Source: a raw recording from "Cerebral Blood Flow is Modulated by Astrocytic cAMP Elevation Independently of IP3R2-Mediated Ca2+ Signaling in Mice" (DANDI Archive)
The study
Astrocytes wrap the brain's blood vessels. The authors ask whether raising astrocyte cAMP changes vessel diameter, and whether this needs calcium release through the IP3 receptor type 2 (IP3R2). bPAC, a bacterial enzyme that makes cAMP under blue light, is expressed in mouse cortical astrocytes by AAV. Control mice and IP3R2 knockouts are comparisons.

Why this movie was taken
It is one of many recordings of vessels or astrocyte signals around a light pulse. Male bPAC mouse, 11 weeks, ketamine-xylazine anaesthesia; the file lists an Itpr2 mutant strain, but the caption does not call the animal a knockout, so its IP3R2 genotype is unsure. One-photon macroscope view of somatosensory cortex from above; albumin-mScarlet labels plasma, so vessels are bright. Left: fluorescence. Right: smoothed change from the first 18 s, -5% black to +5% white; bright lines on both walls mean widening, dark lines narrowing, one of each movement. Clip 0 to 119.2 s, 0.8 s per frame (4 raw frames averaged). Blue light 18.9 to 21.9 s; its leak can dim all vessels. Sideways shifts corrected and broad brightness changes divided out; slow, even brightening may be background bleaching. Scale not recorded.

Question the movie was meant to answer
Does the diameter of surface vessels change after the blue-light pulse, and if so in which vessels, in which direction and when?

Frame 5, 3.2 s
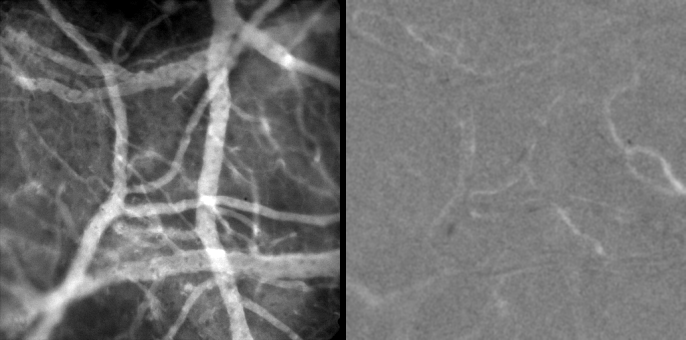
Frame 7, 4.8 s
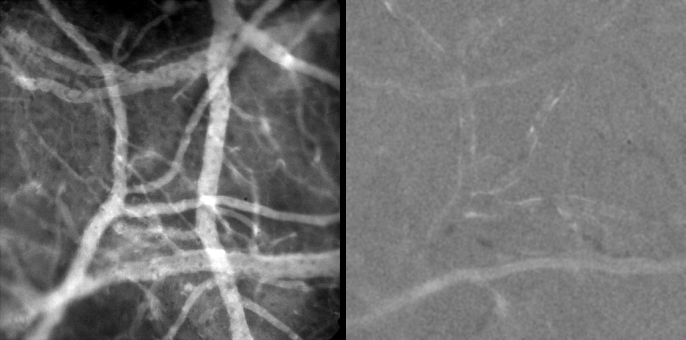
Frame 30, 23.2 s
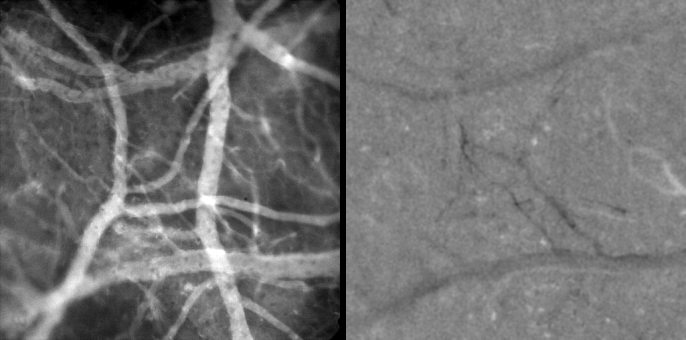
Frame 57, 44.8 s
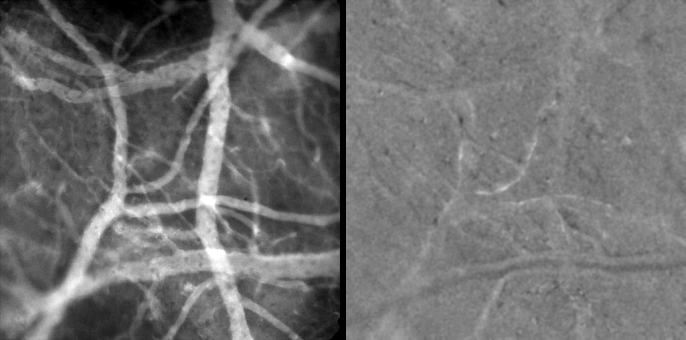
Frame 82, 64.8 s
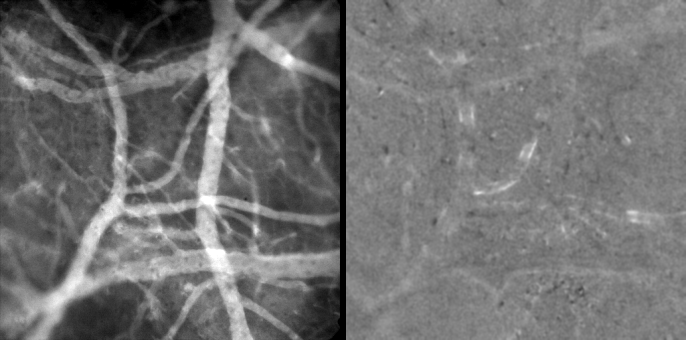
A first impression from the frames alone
Delayed, multi-peaked arteriolar dilation that does not close between its first two peaks. Seen: bright wall lines begin about 6-8 s after the light, strengthen at 33.6-36.8 s, weaken but persist at 44.8-50.4 s, peak again at 54.4 s and vanish near 60.8 s; a weaker, patchier third widening follows at 64-68 s. The central trunk lacks comparable wall lines. Established: one smooth relaxation would give one rise and fall. Inference: a light pulse may raise mean calibre and also amplify or reset slow vasomotion, so astrocyte cAMP could act on the smooth muscle oscillator as well as on resting tone. The pre-light swing in the same vessels leaves chance phase as an alternative.

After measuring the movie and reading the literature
Brain arteries widened twice after one light pulse
After one blue-light pulse meant to raise the messenger cAMP in brain support cells, small surface arteries of one anaesthetised mouse widened by about 3-6%, sagged, widened again some 19 s later and then closed; a second recording in that mouse had nearly the same timing, but a shorter pulse and another mouse did not, so whether the light set the rhythm is undecided.

Whether the light sets the rhythm cannot be decided here: that needs many pulses at random phase and a pressure record, and neither is available. What can be said is as follows.

The arterioles do widen more than once. Across six stretches, 41 of 42 segments are widened at 32-40 s. At 46-49 s, 39 of 42 are narrower than at the first peak, 40 of 42 narrower than at the second, and 39 of 42 still above the median baseline. The network rises at about 30 s, peaks at 36 s, falls to +1.6% near 46 s, peaks again at 54 s, closes at 61-62 s and opens a third time at 66 s. The dip is not unusual in absolute width: the same vessels reached +1.55% before the light. A brightness measure agrees, synthetic changes are recovered, and the central trunk, probably a vein, stays flat, so focus or movement is unlikely. In the oblique branch mostly one wall moves.

The delayed dilation repeats in all three other bPAC plasma movies, two mice in all: 33/34, 33/34 and 15/15 segments, against 6/26 in the single control, where the same measure still recovers most of a synthetic 4%. The record's title reports a cAMP effect on blood flow; its text was not available.

The two-peaked form repeats in one of those three. The other 3 s trial of the same mouse, in a different field, peaks at 35 and 55 s with 34 of 34 segments dipping between. A chance match this close occurred in 1-2% of simulated two-peaked pairs, with a tolerance chosen afterwards. Fluctuations after light also exceed simulated quiet noise. These two results favour a reset. Against it, the two recordings already agree before the light (r 0.72) and not after 75 s; fluctuations around a single hump are as large before the light as after it; a 1 s pulse gives several peaks at other times, with 0 of 34 segments dipping at 46-49 s; and the second mouse has one hump. Hump plus ordinary swings gives at least two peaks in 27-75% of simulations for this mouse. The cAMP sensor, in another mouse, shows one smooth decline.

My reading is one slow dilation with spontaneous vasomotion on top, at 57%. bPAC as its cause rests on one control mouse; smooth muscle and oscillator mechanisms are untested. Stimulus-induced vasomotion is known for sensory input and two-phase dilation for sustained whisker stimulation. What remains new is a possible 19 s repeat after one bPAC pulse, in two trials of one mouse.

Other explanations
(1) The pulse resets or amplifies vasomotion, about 25%. For: timing match in 2 of 2 3 s trials of this mouse, chance 1-2% in simulation; residual correlation 0.48 (p 0.03) at 24-75 s, largest at zero lag; excess residual. Against: agreement already before light; none after 75 s (r -0.24); r -0.03 with the 1 s trial; 0 of 34 segments dip at that time in the 1 s trial and no second peak in the second mouse. The deciding test, many pulses at random phase, cannot be run here. 
(2) Evoked two-phase response or delayed feedback, about 12%. For: the same timing match. Against: second mouse single-humped; smooth cAMP decay in another mouse; depth of dip differs (+1.6 and +0.25%). 
(3) Systemic pressure or breathing swings under ketamine-xylazine: a possible source of the swings within the leading explanation; not recorded, untested. 
(4) Artefact, about 3%: flat central trunk, two measures agree, dip in 39 of 42 segments. 
(5) Blue light or heat without bPAC, about 3%: the one control shows no dilation, and the same measure recovers a synthetic 4% there (median 3.1%, noisier). But it is one mouse, one trial and its individual vessels wander (one loop +2.6% at 62 s).

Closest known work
Nearest: PMC3235153 (passages opened): maintained sensory stimulation evokes vasomotion for about 30 s in cat thalamus, and oscillation can appear after a stimulus stops. Same: stimulus followed by slow vascular oscillation. Differs: sensory stimulus, 0.14 Hz, haemoglobin signal, no astrocyte cAMP. 
PMC11023696 (passages opened): spontaneous and visually entrained vasomotion in awake mice; says that neurovascular signals can affect frequency, amplitude or phase. 
PMC9780254 (passages opened): two-phase dilation with two smooth-muscle Ca2+ drops during 30 s whisker stimulation. 
PMC10487464 (passages opened): astrocyte Gq optogenetics, similar plasma imaging; no evoked dilation attributed to the Gq pathway; mean diameter and its variation unchanged by repeated pulses. 
PMC12715225 (passages opened): spontaneous arterial vasomotion near 0.1 Hz in anaesthetised rats. 
PMC9481242 (passages opened): optogenetic constriction through mural cells. 
Left as new: a possible repeat time of about 19 s after a single bPAC pulse, seen in two trials of one mouse.

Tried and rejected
A high-pass test that suggested amplification was dropped: it also flagged rec_16130146, which has a single hump. Replaced by hump plus simulated noise. The residual correlation of the two 3 s trials was not taken as proof of locking because they agree before the light. The central trunk was dropped as an arteriolar comparison: it joins a broad vein in the mean image and is probably venous; it serves as an optical control. The control movie was first accepted as negative without a sensitivity check; that check was added. In rec_16130146 a slow rise of about 1% precedes the light, and some vessels darken that were not measured, so its onset and selectivity are uncertain. Raw data were averaged 4 to 1 (0.8 s per frame) at 5 Hz, shift-corrected and brightness-flattened: this could soften or alias heartbeat and breathing, but should not add a 10-20 s width cycle to arterioles alone (inference; raw frames were not available). The excerpt is one 119 s window around one pulse, so trial choice can favour a striking case. A first script failed on an import.

